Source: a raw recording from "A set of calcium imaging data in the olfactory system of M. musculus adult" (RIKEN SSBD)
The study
In vivo two-photon calcium imaging of the adult mouse olfactory system, from sensory neurons to mitral/tufted cells, comparing activity during nasal airflow and during odors at several dilutions.

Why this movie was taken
It is one of many odor recordings. The mouse is tracheotomized and artificially sniffed, one cycle per 0.6 s (inferred). GCaMP3 reports calcium in olfactory bulb mitral/tufted cells (dendrites in glomeruli, inferred). Odor: octylamine 1:100 (inferred from the label) for 12 s; onset about 55 s is inferred, not recorded, so offset would be about 67 s. Both panels show the same 274 x 24 µm strip, 0.66 µm per pixel. Top: fluorescence, fixed contrast, lightly smoothed. Bottom: dF/F against the 48-53 s mean, 4 µm blur: black no change, red +30%, yellow +80%, white +150% or more, blue -25%, cyan -50%. The 294 frames, 0.095 s apart, each average 3 scans and cover 48.0-75.9 s of an 81 s recording. Detector offset is not subtracted; motion and bleaching are uncorrected. The narrow strip shows only parts of structures.

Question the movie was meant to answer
Does calcium in this strip change around the odor exposure, and if so where, when and in which direction?

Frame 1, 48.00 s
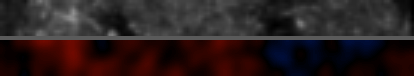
The strip probably crosses glomeruli of the olfactory bulb, where sensory axons expressing one receptor type excite the apical dendrites of mitral and tufted cells, which carry the signal on to the cortex. GCaMP3 in these cells brightens as calcium enters through voltage-gated channels and glutamate receptors. Periglomerular and short-axon interneurons normally restrain this drive, so an odor can raise calcium in some glomeruli and lower it in others. Airflow alone can also drive the cells, since many olfactory sensory neurons are mechanosensitive, so each artificial sniff may pace activity without odor. Octylamine, an amine, will test how odor adds to or subtracts from that rhythm.

The cells are now at pre-odor baseline, about 7 s before the inferred onset. Diffuse GCaMP3 neuropil, probably interwoven dendrites, forms three territories: a brighter one at one end, a broad middle one and a far one, separated by dark gaps that may be vessels or unlabelled tissue. A few compact bright spots could be cell bodies or thick dendrites. Calcium is slightly above the baseline mean in the first two territories and slightly below it around the second gap and in part of the far one. This could be sniff-phase or spontaneous activity, but one frame cannot separate it from noise or tissue motion.

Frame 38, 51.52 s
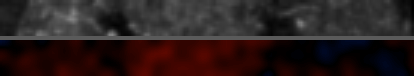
Mitral/tufted dendrites of the first and middle territories already follow the artificial sniff, before octylamine is expected. Their calcium rises and falls about every 0.6 s, swinging some 10-15 percentage points from trough to peak in the first territory and less in the middle one, and the two peak almost together. Each inhalation probably excites them through mechanosensitive olfactory sensory neurons, which are thought to pace the bulb with nasal airflow (PMC5906445), although a trace of odor in the air line could do the same. The far territory's dendrites stay within a few percent of rest and show no clear rhythm, so airflow drive differs between neighbouring glomeruli. That selectivity, and fine structures holding their positions, make tissue movement with each sniff a poor explanation. Repeats of this trial show the same pacing.

At 51.52 s the middle territory's dendrites rise on a sniff peak to about +8% across nearly their whole width, the largest rise they have shown so far. Dendrites within one glomerulus share sensory input and can be electrically coupled, so one stronger shared burst is plausible; a single event of this size could also be spontaneous.

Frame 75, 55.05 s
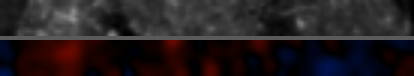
The mitral/tufted dendrites keep following the airflow, with no odor response by the inferred onset. In the first territory calcium peaks with nearly every sniff, at about +5 to +8% and then down to -5 to -8%, and the middle territory's dendrites mostly rise and fall with it. Their shared rise at 51.5-51.7 s was one larger burst, back near baseline by 51.9 s. The lower calcium near 53.8 s and the higher calcium near 54.5 s in both territories are therefore opposite phases of the sniff cycle, on top of a small sag in all three territories around 53-54 s. The far territory's dendrites show that slow sag but no clear rhythm, so they still receive little airflow drive.

The first territory's dendrites are up again at 55.05 s, at about +7%, one sniff after their peak near 54.57 s. The size and timing fit the airflow rhythm, so this is not yet evidence for octylamine. An odor response should break out of that range and persist.

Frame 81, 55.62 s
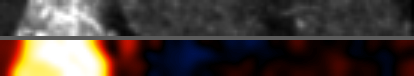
Mitral/tufted dendrites in the first territory are now strongly excited, very probably by octylamine. Calcium peaks at about +10% with the sniff at 55.14 s, is only about +15% at 55.33 s, jumps to about +70% one frame later and +120% by 55.52 s, and is near or above +150% over most of the territory by 55.62 s. The whole territory rises almost together, including a curved process, probably a dendrite, along its edge by the first gap. Such a sharply bounded, synchronous rise suits one glomerulus: sensory axons sharing a receptor release glutamate together, and in other work dendritic coupling and glutamate spillover further synchronize its mitral/tufted cells.

The middle and far territories stay within their earlier range, so this odor drive is selective; the middle one's slight dips are not yet evidence of inhibition. Structures hold position, so movement cannot explain the jump. The small peaks near 54.5 and 55.1 s lie one sniff apart and fit the airflow rhythm, so the odor response itself begins at about 55.3-55.4 s.

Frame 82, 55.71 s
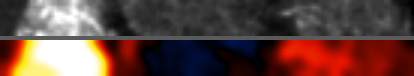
Mitral/tufted dendrites in the far territory now appear to be recruited, almost 0.4 s after the first territory passed +30%. Within one frame their calcium goes from near baseline to about +30% or slightly more across the part beside the second gap, with a weaker rise farther out, and the thin process there brightens too. This exceeds the earlier flicker and stops near the gap, so it probably marks odor input to a second glomerulus. The delay is shorter than one inferred sniff. Sensory neurons with a less sensitive receptor could reach threshold later as octylamine builds up, or local inhibition could postpone the dendrites' firing. A brief shift in depth could also contribute, so the rise needs to persist.

The first territory stays at or above +150% over most of its width, where the display saturates and hides any further increase. The middle territory remains slightly below baseline, still too weakly to establish inhibition.

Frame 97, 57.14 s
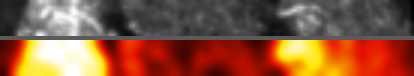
Mitral/tufted dendrites of the far territory fire a strong initial burst and then adapt, which supports recruitment of at least one more odor-driven glomerulus. Calcium climbs there from about +20-30% to about +120% by 56.0-56.1 s, lighting up individual branches. From about 56.2 s it falls, unevenly: the outer part drops to roughly +40% by 57.14 s, while the part beside the second gap, with its thin process, holds near +80% or more. The odor is inferred to be still on, so feedback inhibition, weakening receptor input or depolarization block of the sensory neurons probably curtails firing. The two parts may be separate glomeruli or differently driven cells.

The first territory stays strongly excited but eases at 56.00, 56.57 and 57.14 s, recovering between. This is sniff-paced input riding on the odor response, though display saturation hides the peaks.

The middle territory's dendrites dip to about -6% near 56.0 s, then rise from about 56.5 s into a weak, broad response, clearest beside the first gap. The dip is small, but one follows the first territory's onset in each of three repeats of this odor, so brief lateral inhibition followed by slow excitation is likely. Scattered light from the first territory may add to the rise at the near edge.

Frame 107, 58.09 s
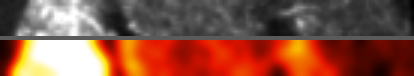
The glomerular territories now follow diverging courses while octylamine is inferred to be still on. Mitral/tufted dendrites in the outer far territory lose nearly all of their response, from about +30-40% to close to baseline by 58.09 s. Beside the second gap, calcium also declines, but later and only to about +40-50%, and the thin process dims with it. The gradual fall suits reduced firing followed by calcium clearance and GCaMP3's slow decay; adaptation of sensory input or interneuron inhibition could be responsible.

Meanwhile, the middle territory's dendrites strengthen to about +30%, and more beside the first gap, mostly by 57.62-57.81 s. This now exceeds baseline flicker, so weak, slow excitation looks more likely. The gap itself rises less, which makes light spreading from the first territory a poorer explanation, and opposite trends argue against one shared depth shift.

The first territory stays strongly driven, easing near 57.81 s and recovering by 58.09 s, again compatible with sniff pacing.

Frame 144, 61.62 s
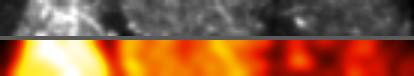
Mitral/tufted dendrites keep redistributing their activity under inferred steady octylamine. In the middle territory, calcium averaged over the sniff climbs over about 3.5 s from roughly +30% to about +55%, higher along the edge by the first gap and along an oblique process, probably a dendrite, that grows more distinct. This ramp supports slow excitation, perhaps from weaker receptor input accumulating or inhibition relaxing. Sniff-paced bursts now ride on it, peaking about 0.1 s after the first territory's. The first territory's dendrites still peak near display saturation with every sniff, but fall further between bursts, from about +120% near 58.4 s to about +100% by 61.4 s, consistent with mild adaptation.

Beside the second gap, the broad response and thin process fade by 58.66 s, leaving a compact spot, perhaps a cell body or thick dendrite, at around +35-55% while its outer neighbours fall to about +10%. The same spot stands out in repeats, so it probably has separate or less adapting drive.

Outer far dendrites stay within 10% of baseline until about 60.6 s, then rise in sniff-sized steps to about +18% at 60.85 s and +30% at 61.33 s, where they hold. The steps suggest that each inhalation is beginning to drive them again, perhaps as inhibition or adaptation eases.

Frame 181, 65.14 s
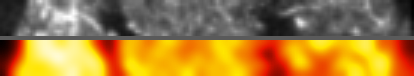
Mitral/tufted dendrites in the far territory are excited a second time, before the inferred odor offset, and now each sniff drives them. Calcium in the outer part climbs burst by burst, peaking at about +45% near 62.4 s, +64% at 63.7 s, +83% at 64.38 s and +98% at 64.9 s; at 65.14 s it sits between bursts at about +75%. Individual branches and the thin process by the second gap light up again in place, and repeats of this odor show the same return, which argues against a chance depth shift. The growing bursts suggest recovering excitability, waning interneuron inhibition or rising odor drive.

The middle territory's dendrites climb further, from about +55% to about +80% averaged over the sniff, and their bursts grow too, to about +90% at the peaks. The first territory eases a little more, to about +115% on average, consistent with mild adaptation. Thus response strength becomes more alike across the glomeruli, but timing does not: the first territory's calcium peaks earliest in each sniff, the middle one's about 0.1 s later and the far one's about 0.2 s later. Before odor the first and middle had peaked almost together, so octylamine has shifted when in the sniff these cells are active as well as how strongly.

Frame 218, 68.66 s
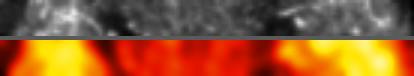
Mitral/tufted activity now reorganizes around the inferred odor offset near 67 s: all three territories lose about one sniff-driven burst, then resume differently. Until 67.2-67.3 s every sniff still drives them, with burst peaks near +125% in the first territory, above +90% in the middle one and up to about +110% in the outer far one. Calcium then falls everywhere. The first territory reaches about +55-60% at 67.9-68.0 s and fires again by 68.28 s, to about +110%. At that moment the middle territory is still near +22% and the outer far one near +40%, so a shared depth shift is unlikely. The far territory's dendrites return to about +90% by 68.66 s, while the middle one's bursts regain only about +38% and their oblique process stays dim.

Repeats show the same interruption, with its low point about 12.4-13 s after the first territory's onset, which supports a 12 s exposure ending close to 67 s. Loss of octylamine drive, perhaps with a brief disturbance of airflow as the odor is switched off, could cause it. The bursts that follow are much larger than the pre-odor ones in every territory, including the far one, which had no clear airflow rhythm before. Lingering odor, or circuits made more excitable to airflow, could sustain them.

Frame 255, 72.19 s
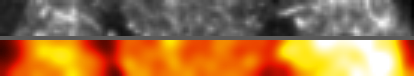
Mitral/tufted dendrites in the far territory reach their strongest activity so far about 4-5 s after the inferred odor offset, and every sniff drives them. In the outer part, burst peaks are near +100% until about 69.8 s, then climb to about +120-130% by 71.04-72.19 s, with the brightest patches at +150% or more; between bursts calcium still falls to about +95-100%. Branches and the thin process brighten in place.

The first territory's dendrites decline slowly, from about +90% to about +80% averaged over the sniff, so lingering octylamine driving every glomerulus equally cannot explain the far rise. Interneuron inhibition may be lifting. Alternatively, sensory neurons driven into depolarization block may resume firing as odor washes out; sodium-channel inactivation that limits their firing at high concentration has been proposed in other work (PMC6045664).

The middle territory's dendrites recover from about +30% to about +43% on average, so their fall near offset was not simply loss of odor drive. Their bursts and the far territory's now peak about 0.3 s after the first territory's, nearly half a sniff cycle later, compared with 0.1-0.2 s during odor. The territories therefore alternate within each sniff, which a shared movement or brightness change would not produce. Glomeruli with different receptor input or inhibition could settle at such different phases.

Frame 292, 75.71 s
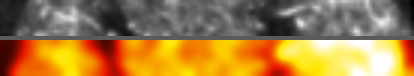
Mitral/tufted dendrites remain active in all three territories 8-9 s after the inferred odor offset, and each sniff still drives them. GCaMP3 fluorescence decays at about 1-5 per second (PMC4630588), so lingering indicator signal alone cannot hold it up this long; continuing input or firing must sustain it.

The middle territory's dendrites climb slowly, from about +43% to +56% averaged over the sniff, with burst peaks reaching about +70%. That is still well short of their roughly +80% average late in the odor. The darkest part of the first gap stays flat near +20%, which makes scattered light or a general brightness drift a poor explanation. Waning inhibition or returning sensory input could produce this second ramp.

The far territory's dendrites stop building: their outer part swings between about +100% and +135% with each sniff, and its brightest patches saturate the display at the peaks. The first territory's dendrites still decline gently, to about +75%, and their bursts shrink, but they keep peaking nearly half a cycle before the other two. Lingering octylamine could contribute, but each glomerulus's different history and timing suggest that receptor sensitivity and local circuits shape the aftermath.

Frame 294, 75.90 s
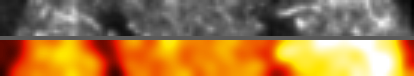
The mitral/tufted dendrites stay in their raised, sniff-paced post-odor state over these last 0.19 s, with no new response. The middle and far territories crest together at 75.80 s, at about +68% and, in the outer far part, +138%, where patches saturate the display. One frame later the middle territory's dendrites ease by about 10 percentage points and the far one's slightly less, as expected when calcium begins to fall after a sniff-driven burst. The first territory, out of step with them, is near the bottom of its cycle at about +65%.

Calcium in this strip therefore changes mainly upward around the odor: fast in the first territory, slow in the middle one after a small dip, and early, lapsing, then returning more strongly in the far one. Octylamine also moves the sniff-paced bursts apart in time. Uneven receptor drive and local inhibition probably shape these courses. The excerpt ends with all three territories still raised, so later recovery is not shown.

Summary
Olfactory sensory axons excite mitral/tufted dendrites in glomeruli, interneurons restrain that drive, and GCaMP3 reports the resulting calcium. From 48 to 55.2 s, airflow alone paced the first and middle territories once per 0.6 s sniff, by roughly ±5%, but not clearly the far one. Around the inferred octylamine onset, the three territories, probably belonging to separate glomeruli, took different courses. The first jumped from about +15% at 55.33 s to about +150% by 55.62 s, then eased slowly, to about +75% at the end. The middle one dipped slightly near 56 s, climbed to about +80% by 65-66 s, fell to about +22% at 68.28 s and climbed again to about +55%. The far one responded from 55.71 s, lapsed in its outer part by 58.66 s, returned from about 60.7 s, and from about 71 s held its highest level, with outer bursts of about +120-138%. Sniff-paced bursts grew in all of them with odor and separated in time. All three skipped about one burst at 67.4-68.6 s. Receptor sensitivity and local inhibition probably shape these differences, but neither was measured. All were still raised at 75.90 s.

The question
The movie answers this largely. Calcium clearly changes, mainly upward. Frames at 55.33-55.62 s show the first territory's abrupt, bounded rise, while 58.09 s shows selective responses: strong first, weak middle, fading outer far. Frames at 68.66 and 75.90 s show excitation persisting after the inferred offset, strongest in the far territory. Three repeats of the same odor show the same courses, including the early dip in the middle territory and an interruption with its low point about 12.4-13 s after onset, which supports the inferred 12 s exposure and makes chance movement in depth an unlikely cause. The middle territory's dip is small, so inhibition there is likely rather than established. Odor timing is still inferred and no air-only trial was compared. Display saturation hides peaks, and unsubtracted detector offset makes dF/F amplitudes too low by an unknown factor.

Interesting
1. The territories' sniff-paced bursts changed phase. The first and middle peaked almost together before odor; with octylamine the middle lagged the first by about 0.1 s and the far by about 0.2 s, and after offset both lagged by about 0.3 s, nearly half a cycle. All four trials agree, so I am confident of the shift. Whether the shift carries odor identity is a guess; other odors and dilutions, with airflow recorded, would test it.

2. The far territory's dendrites responded most strongly after the inferred offset, and by then followed a sniff rhythm that was not clear in them before odor. Sensory axons may recover from depolarization block, inhibition may lift, or odor may linger. I am confident of the rise but not its cause. Recording odor concentration and sensory-axon calcium together, across dilutions, would help separate these.

3. Neighbouring territories differed greatly in speed: the first rose within about 0.3 s, the middle over several seconds. Beside the second gap, a compact spot also stayed at about +35-55% from 58.66 s while its outer neighbours fell to about +10%, again in every trial. Receptor affinity or interneuron inhibition could set these differences. I am less sure that each territory is one glomerulus or that the spot is one cell. Volume imaging, single-cell tracing and local GABA-receptor block would test it.

